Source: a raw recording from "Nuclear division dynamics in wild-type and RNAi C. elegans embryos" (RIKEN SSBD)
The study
A collection of 3D time-lapse DIC recordings of early C. elegans embryos, either wild type or with one gene silenced by RNAi, made to measure nuclear division dynamics.

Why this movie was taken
It is one of the wild-type (N2) recordings in the collection; no gene is silenced and no treatment is stated. It was not selected for what it shows and may be uneventful. Imaging is label-free DIC, so there are no fluorescent markers and grey levels reflect optical relief, not the amount of any molecule. The six panels are six focal planes of the same embryo, 3.5 µm apart, in reading order; a nucleus can pass from one panel to the next, and the same nucleus may appear in neighbouring panels. There are 180 frames, 40 s apart, from 0 to 119.3 min. Time zero is the start of recording; time since fertilisation is not recorded. Anterior is not marked. The stated scale is 0.158 µm per pixel; frames were shrunk, and it is not stated whether the scale refers to the shrunk copy. Each frame was divided by its median brightness, so overall brightness changes over time cannot be interpreted. 28 frames are missing from this copy and appear black; these are gaps in the copy, not events.

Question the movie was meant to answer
When and where do nuclei divide in this wild-type embryo during the recording, and how do their number, position and timing change?

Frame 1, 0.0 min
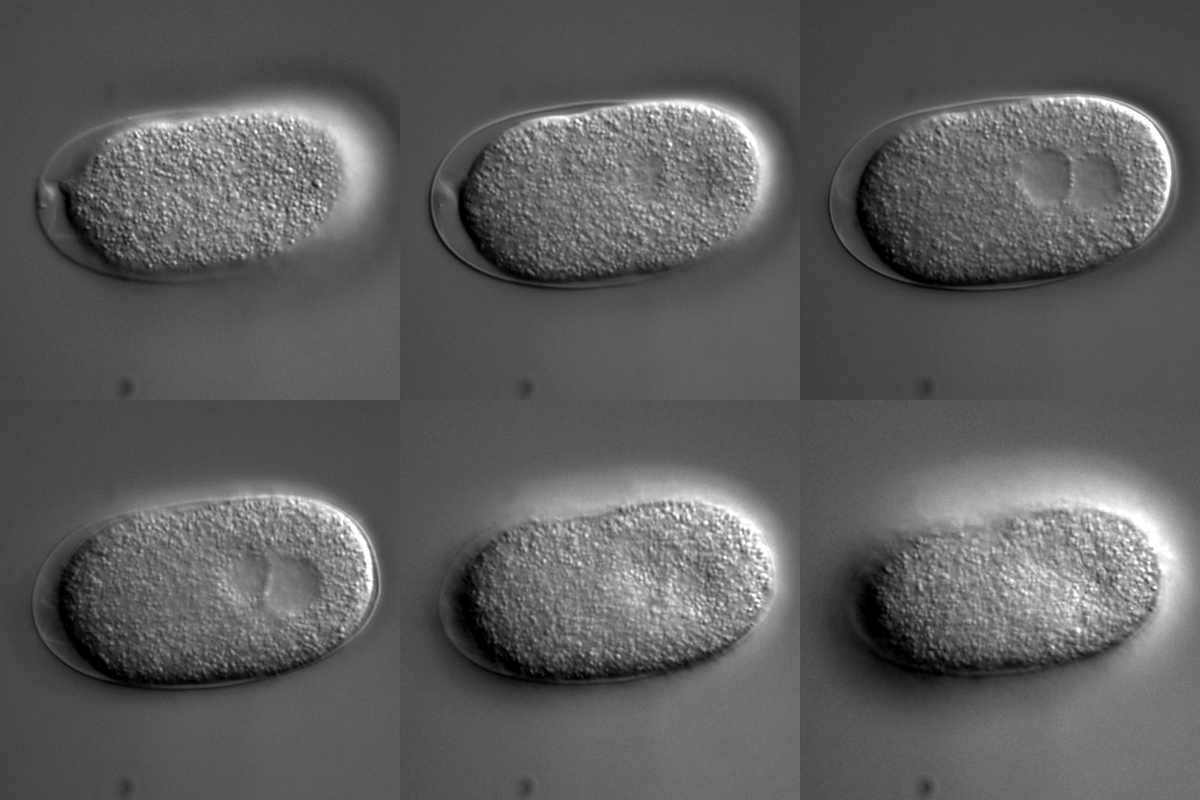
This is a one-cell C. elegans zygote at pronuclear meeting, its egg and sperm genomes still in separate envelopes. Two smooth, round pronuclei press together in the middle focal planes, parted by a thin boundary; they stand out because they exclude the yolk granules and other organelles that roughen the cytoplasm. No furrow or second cell is present, so the first mitosis lies ahead.

The pair sits well off-centre, near one end. In wild-type zygotes the sperm brings the centrosomes and its entry site normally sets the posterior; the egg pronucleus then travels along sperm-aster microtubules, by dynein, to meet its partner there. The near end is therefore probably posterior. A small body in the gap beneath the eggshell at the opposite end is probably a polar body, which would fit that end being anterior. Gentle indentations of the surface may be remnants of the cortical contractions that accompany polarisation.

From other work, the pronuclei should next move to the centre and rotate, and a posteriorly displaced spindle should split the zygote into a larger AB and smaller P1, with AB dividing before P1. With no gene silenced, this recording gives the normal timing and placement of those divisions, a reference for the RNAi embryos.

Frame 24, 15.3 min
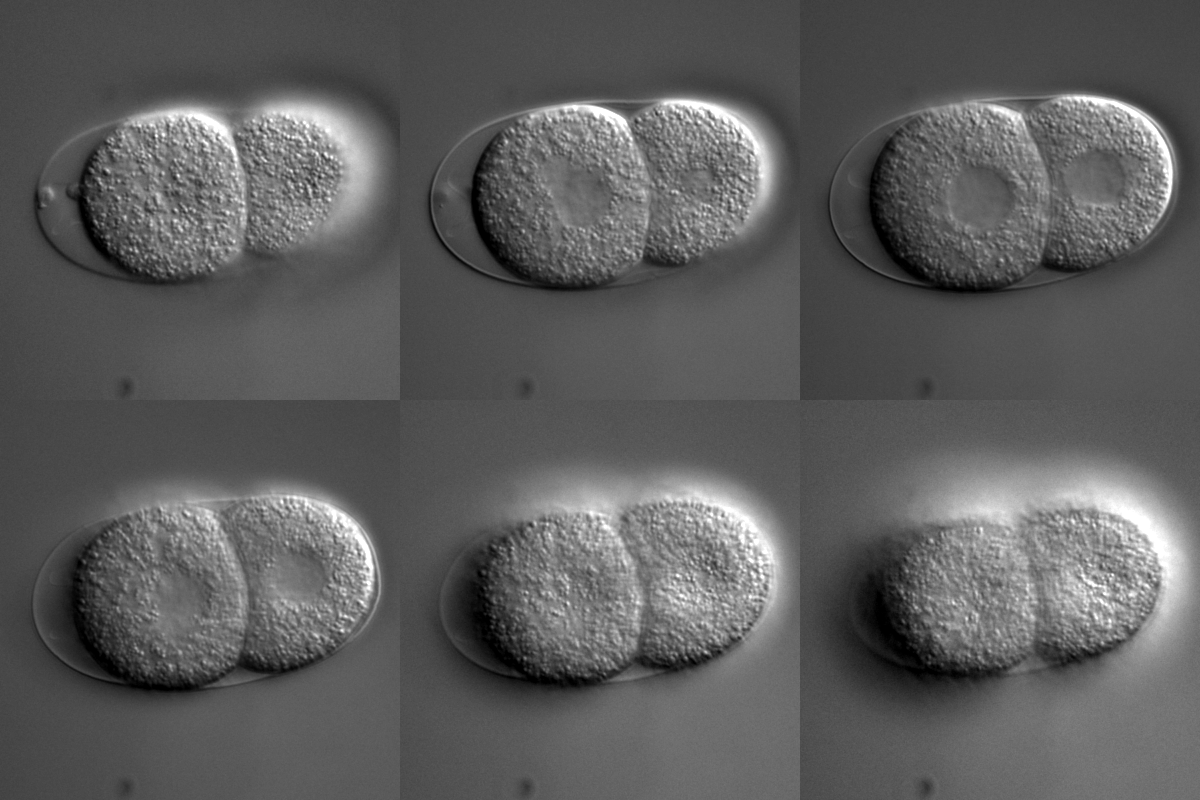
The zygote has completed its first mitosis and divided unequally, and both daughters are now in interphase or early prophase. The joined pronuclei moved to the cell centre within 2.7 min, presumably pulled by microtubules and dynein. They also turned by about 90°, so that their shared boundary, first across the long axis, came to lie along it; in other work this rotation aligns the centrosomes, and hence the spindle, with the anterior-posterior axis. By 3.3 min their outlines were gone, and a faint smooth zone then stretched along the long axis, consistent with a spindle that excludes yolk granules. The furrow was clear by 6.0 min and a complete boundary separated two cells by 8.0 min.

The larger daughter lies toward the polar body, supporting the earlier axis assignment: it is AB and the smaller is P1. In wild type, PAR polarity strengthens posterior spindle pulling, which displaces the cleavage plane.

Small nuclei had re-formed in both cells by about 9-11 min and have since enlarged, as import swells them; AB's is larger. AB has also rounded, turning the flat interface convex toward P1. That may reflect cortical stiffening before AB divides first, but both nuclei remain intact.

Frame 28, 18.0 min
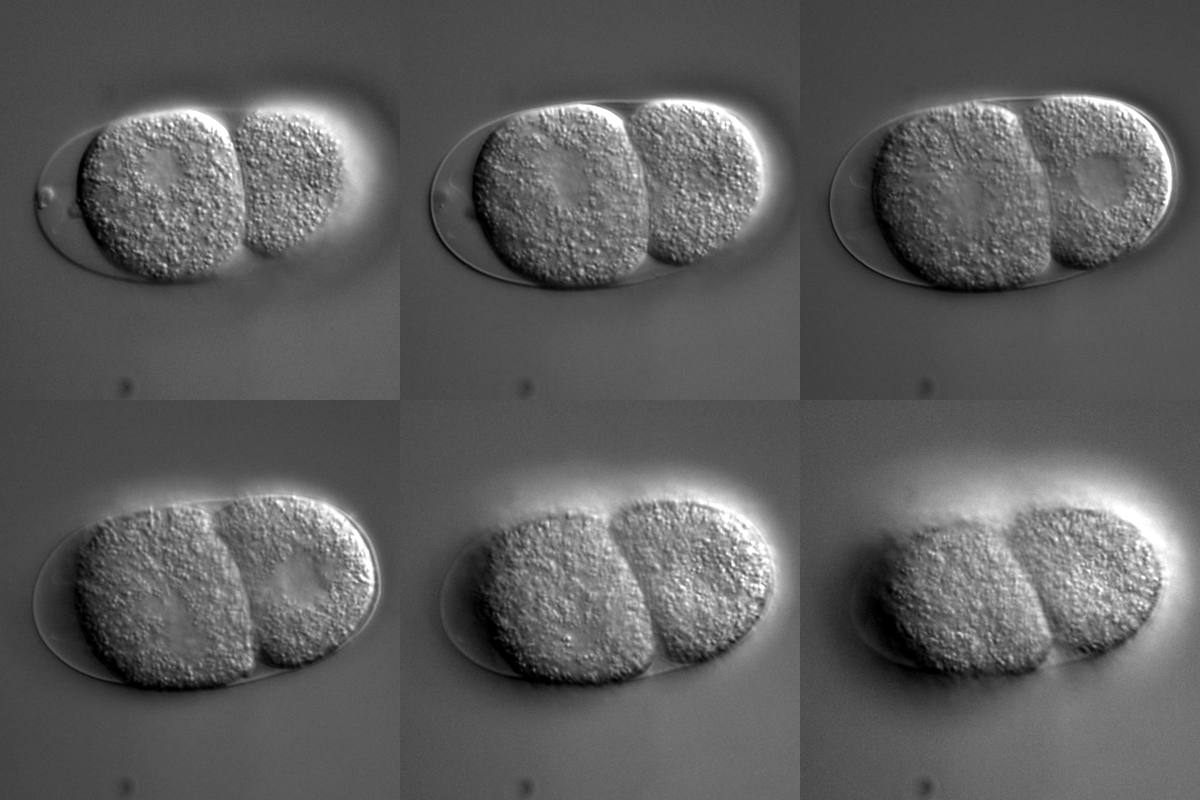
AB has entered mitosis ahead of P1 and is probably in anaphase by 18.0 min. Its nuclear outline began to blur at 16.0 min and was lost by 16.7 min, consistent with envelope breakdown letting granular cytoplasm in. By 18.0 min granule-poor zones run from one flank of AB in the shallowest plane, through its middle, to the opposite flank in the deeper planes. These are probably the spindle and its two asters, lying across the long axis and tilted in depth.

In wild type, AB keeps this transverse orientation, whereas PAR-dependent rotation aligns P1's spindle with the long axis. AB now bulges toward P1 along one side, so their interface slants, most clearly in the deeper planes; the elongating spindle, confined by the eggshell, is probably starting to skew. No furrow is visible in AB yet.

P1's nucleus remains visible, though hazier at 18.0 min. In other work, AB's lead reflects size and unequal cell-cycle regulators, including PLK-1 and CDC-25.

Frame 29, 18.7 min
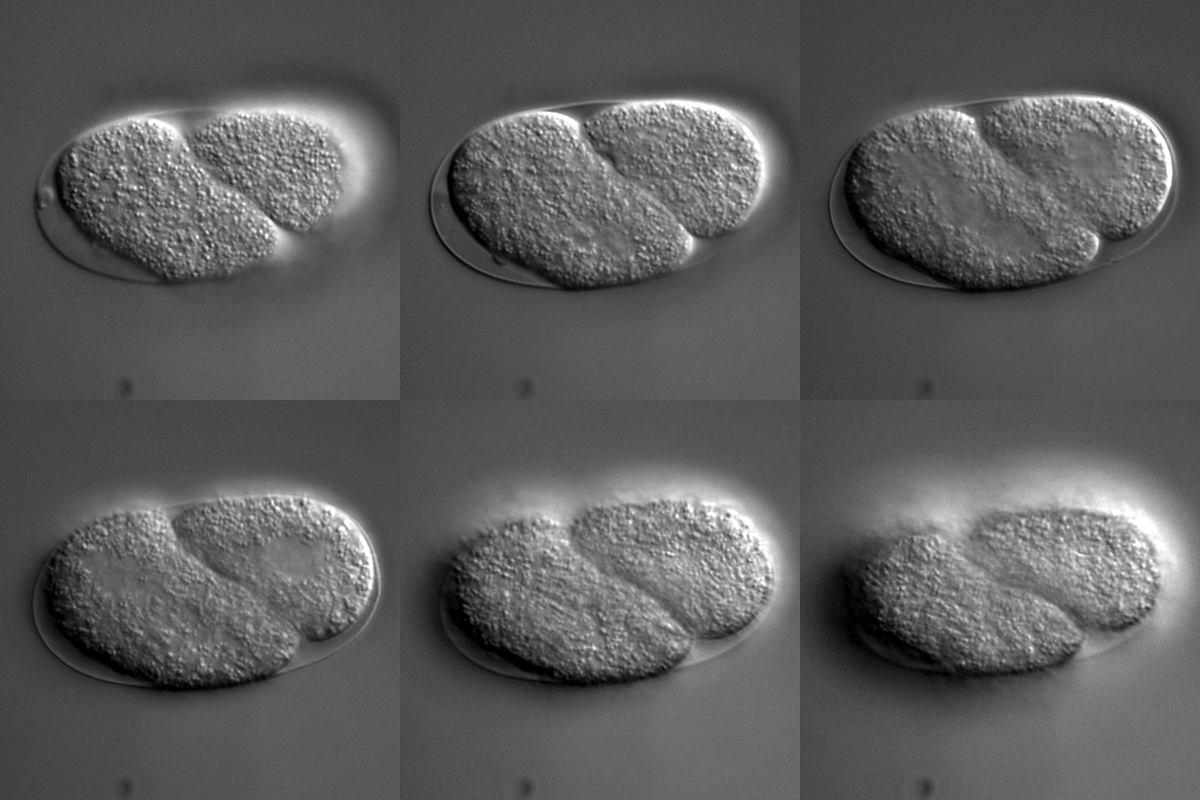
AB's elongating anaphase spindle has skewed within 40 s, turning the cell from transverse toward the long axis. One end of AB has slid posteriorly along P1's flank while the other has moved into the space at the anterior end, and the AB-P1 interface now runs steeply oblique through all six planes. An elongating spindle confined by the eggshell would produce this, probably helped by cortical flows.

In wild type, the posteriorly sliding end becomes ABp and marks dorsal, so this flank is probably dorsal and P1 is being pushed ventrally. Granule-poor zones, probably the separating poles or asters, now lie toward AB's two ends in the middle planes, so the earlier depth tilt has apparently changed. AB's outer edge has flattened, perhaps an early sign of furrowing, but it remains undivided.

P1's smooth nuclear zone has lost its crisp outline and broadened, suggesting envelope breakdown and mitotic entry about 2 min after AB.

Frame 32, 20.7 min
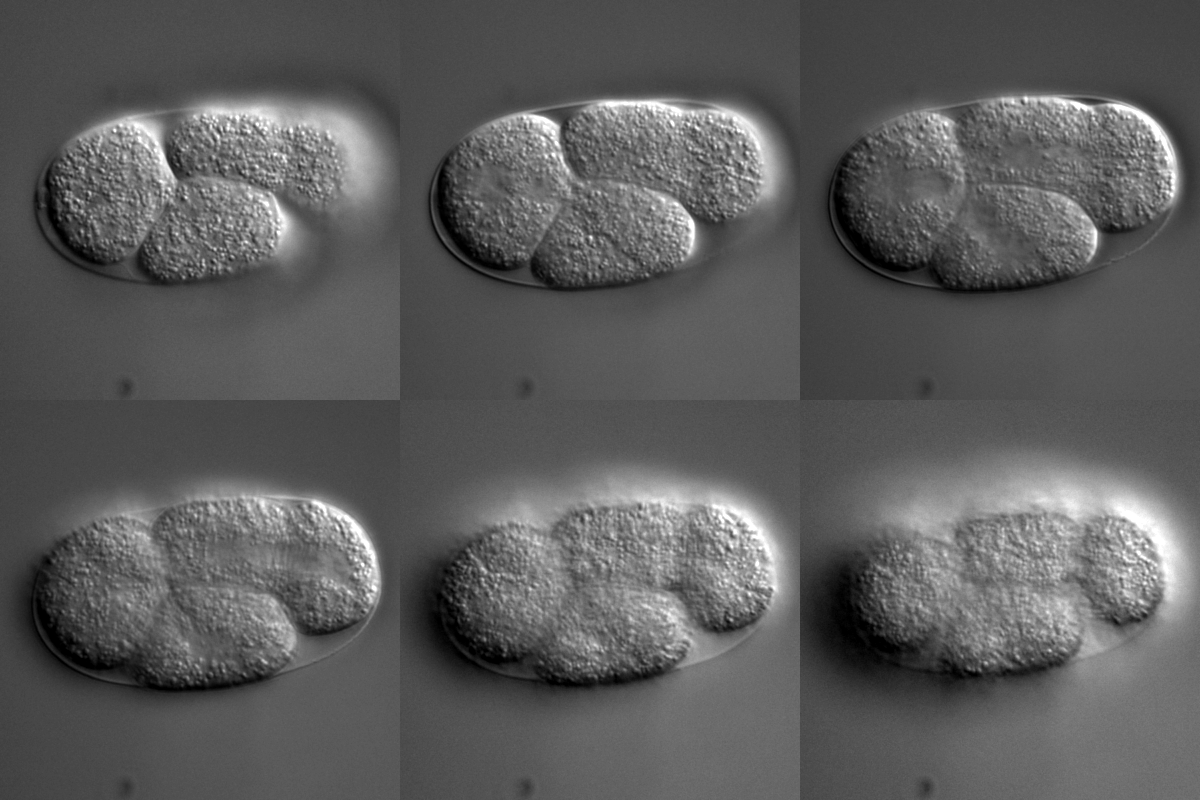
AB has finished dividing and P1 is now in cytokinesis, so the embryo is reaching its four-cell arrangement. By 19.3 min AB was pinched from opposite sides, and by 20.7 min a boundary separates anterior ABa from ABp. A contractile actomyosin ring, positioned by the anaphase spindle, would drive this closure. ABp lies on the flank called dorsal earlier, supporting that assignment. Neither AB daughter shows a crisp nucleus yet.

P1's granule-poor zone stretched along the long axis from 19.3 min, consistent with the aligned, elongating spindle expected in wild type. By 20.7 min its furrow lies posteriorly, marking out a larger EMS and smaller P2. The cells look separated in the two deepest planes, but a smooth band, probably the spindle midzone, still bridges the middle planes; ingression is therefore uneven. P1's furrow appears about 1.3 min after AB's, roughly preserving the mitotic lag. Future EMS already touches ABa and ABp, with P2 close to ABp's posterior end.

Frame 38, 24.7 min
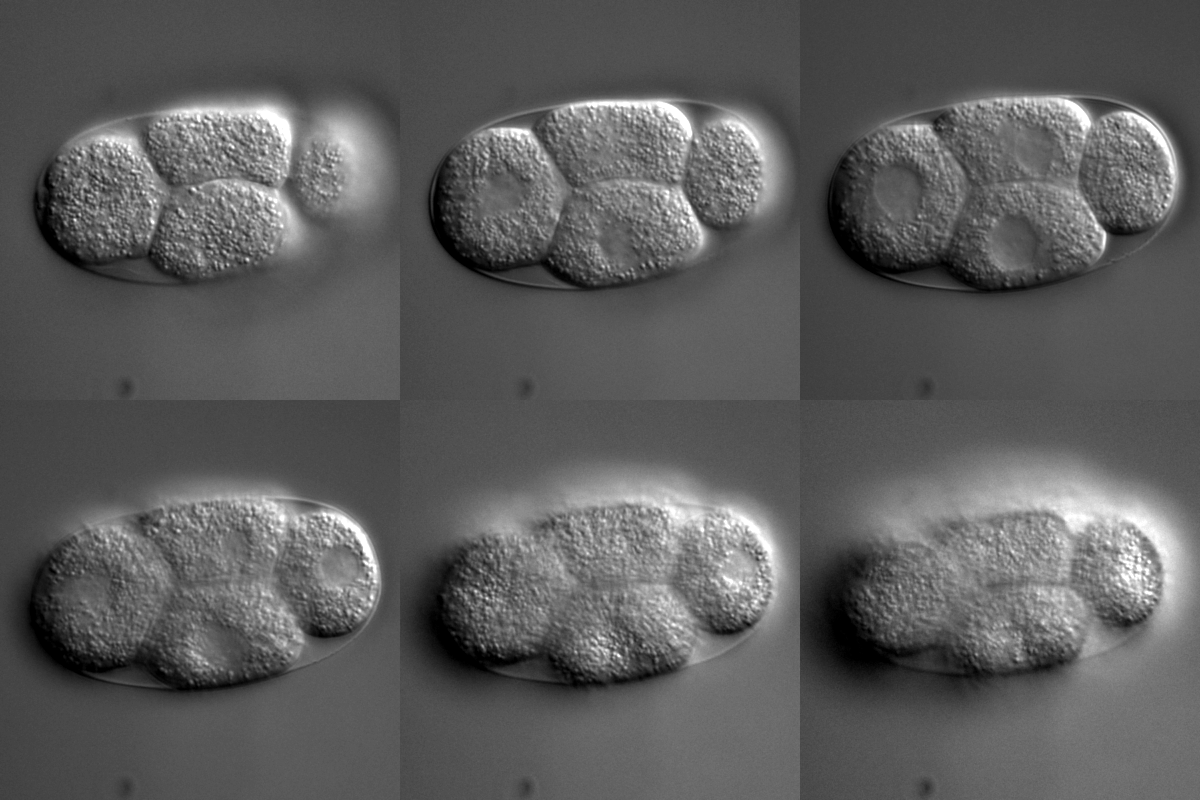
The embryo has completed its second round of divisions and is now a four-cell embryo in interphase. P1's cytokinesis finished quickly: the bridge that remained at 20.7 min was gone by 21.3 min, leaving a boundary between EMS and P2 in every plane. As the two cells separated, ABp lost its rounded posterior end, broadened against EMS and came up close to P2. By 24.0 min it bulged into EMS, suggesting that adhesion and cortical tension were reshaping the contacts.

A round nucleus was emerging in ABa by 22.0 min, and all four cells had distinct nuclei by 24.0 min, consistent with envelope reassembly and swelling by import. ABa, ABp and EMS nuclei lie in the shallower middle planes; P2's smaller nucleus lies deeper. EMS's nucleus sits posteriorly, toward P2.

In other work, P2 uses this arrangement to signal through Notch to ABp and through Wnt and MES-1/SRC-1 to EMS; this signalling is not visible here.

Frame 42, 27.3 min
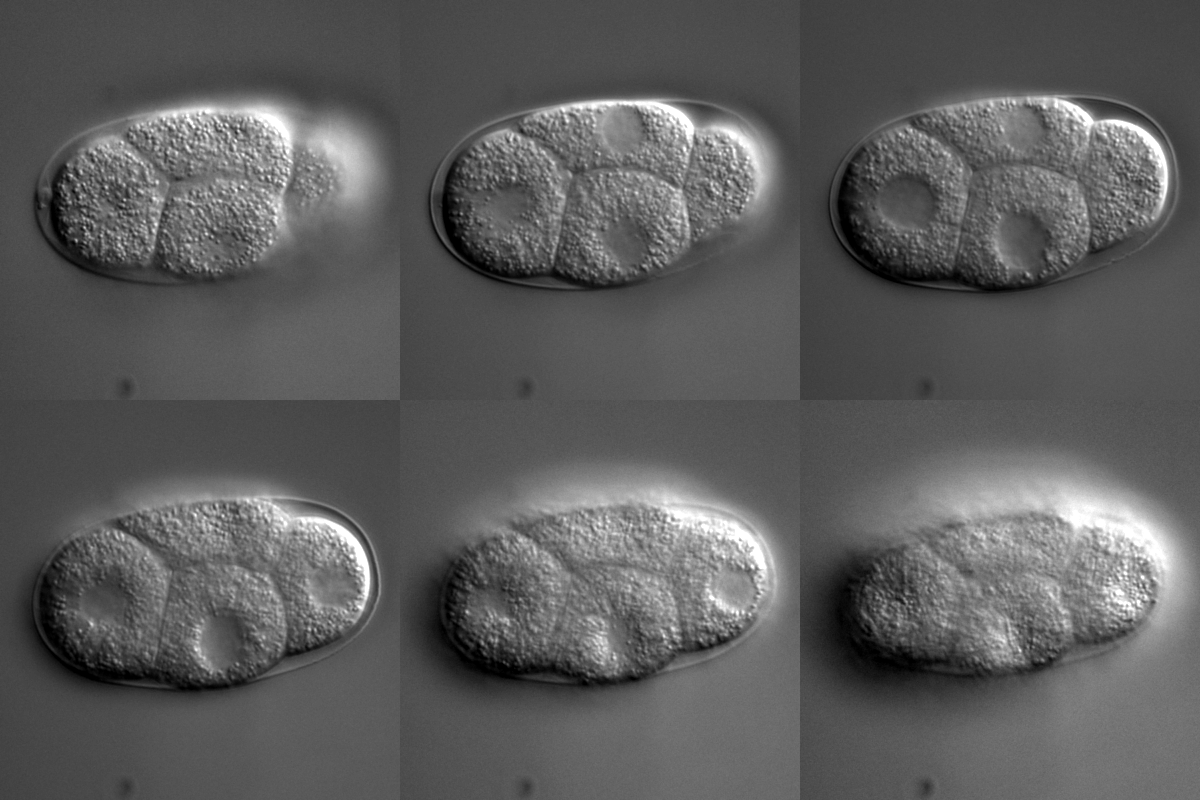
The embryo remains at the four-cell stage, with every nucleus intact, but its cells are packing more tightly. P2 has shifted toward the flank called dorsal, especially from 26.0 min. It now meets ABp along a broad face, leaving space beneath the eggshell on its EMS side. ABa and ABp have closed the groove between them, while EMS has flattened and extended forward along ABa. ABp has become rounder and bulges further into EMS. Differences in adhesion and cortical tension within the confining shell probably drive this compaction; in other work, P2-ABp contact permits the Notch signal that distinguishes ABp from ABa.

The nuclei have grown sharper, with ABp's visible in more planes, consistent with continued import during interphase. EMS's nucleus has moved away from ABp and into a shallower plane while staying posterior; microtubule forces or the cell's change in shape could explain this. P2's nucleus remains deeper and smaller. No nucleus shows envelope breakdown, so AB-cell mitosis has not visibly begun.

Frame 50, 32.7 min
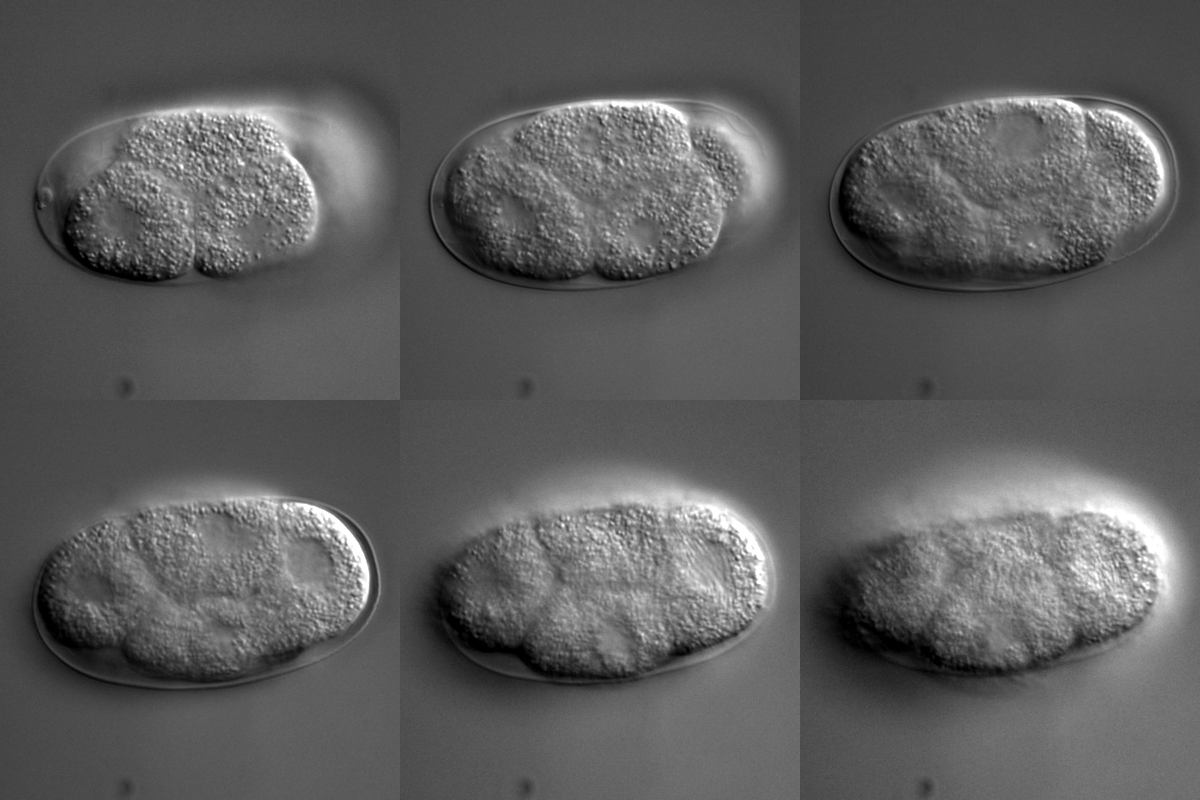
ABa and ABp have divided almost synchronously, ahead of EMS and P2, so the embryo is now at or very near six cells. Both AB nuclei were crisp at 28.0 min and had blurred by 30.0 min, consistent with envelope breakdown. By 32.0 min each cell had separate lobes in the shallow and deep planes, with only smooth, ill-defined cytoplasm between them. The spindles therefore ran mainly through depth. Their furrows lie nearly parallel to the focal planes, so closure cannot be confirmed, and daughter nuclei are still faint.

Between 30.7 and 32.0 min both spindles skewed: the shallow daughters moved posteriorly and the deep ones lie more anteriorly. In wild type, chiral actomyosin flows help tilt these spindles, placing left daughters anterior. The deep daughters are therefore probably ABal and ABpl, which fits the earlier axes if the image is not mirrored.

EMS's nucleus has moved deeper and become hazier, perhaps approaching mitosis. P2's nucleus persists, and P2 has shifted back toward EMS's flank, probably pushed by ABp's daughters.

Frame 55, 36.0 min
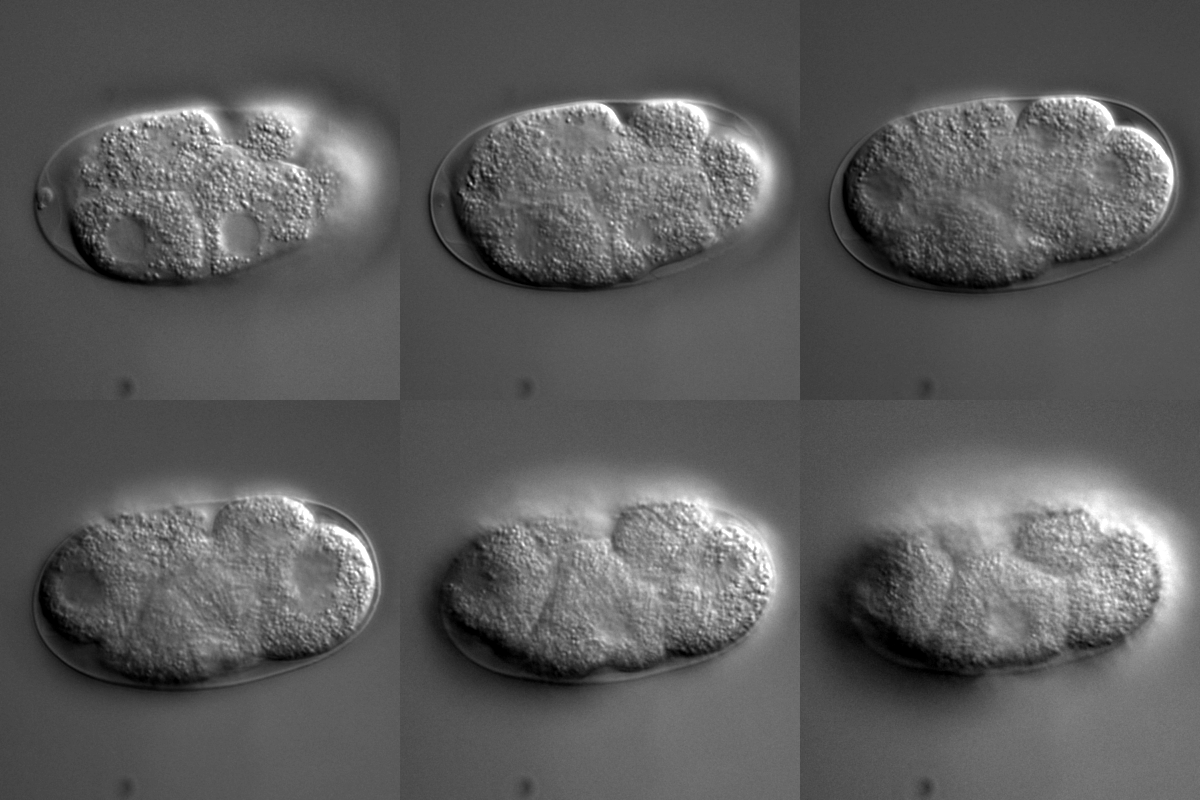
EMS has divided, so the embryo now has seven cells: four AB granddaughters, MS, E and an undivided P2. EMS's nucleus was already hazy at 32.7 min and its outline faded into a broader granule-poor zone over the next two minutes, consistent with envelope breakdown. EMS was unfurrowed at 34.7 min, but by 36.0 min a deep cleft on its ventral side separated anterior MS from E, which abuts P2. Neither daughter shows a crisp nucleus yet. MS lies mainly in shallower planes while E reaches the deepest, so the division was probably tilted in depth. In other work, Wnt and SRC-1 signals from P2 orient this spindle and specify E as the gut founder.

The AB daughters' nuclei have re-formed and swollen, sharpest in ABar and ABpr, supporting completed divisions. ABpl has spread ventrally between ABal and E in the deep planes, probably occupying space EMS vacated. P2's nucleus persists but is hazier than at 34.7 min, perhaps nearing mitosis or shifting in depth.

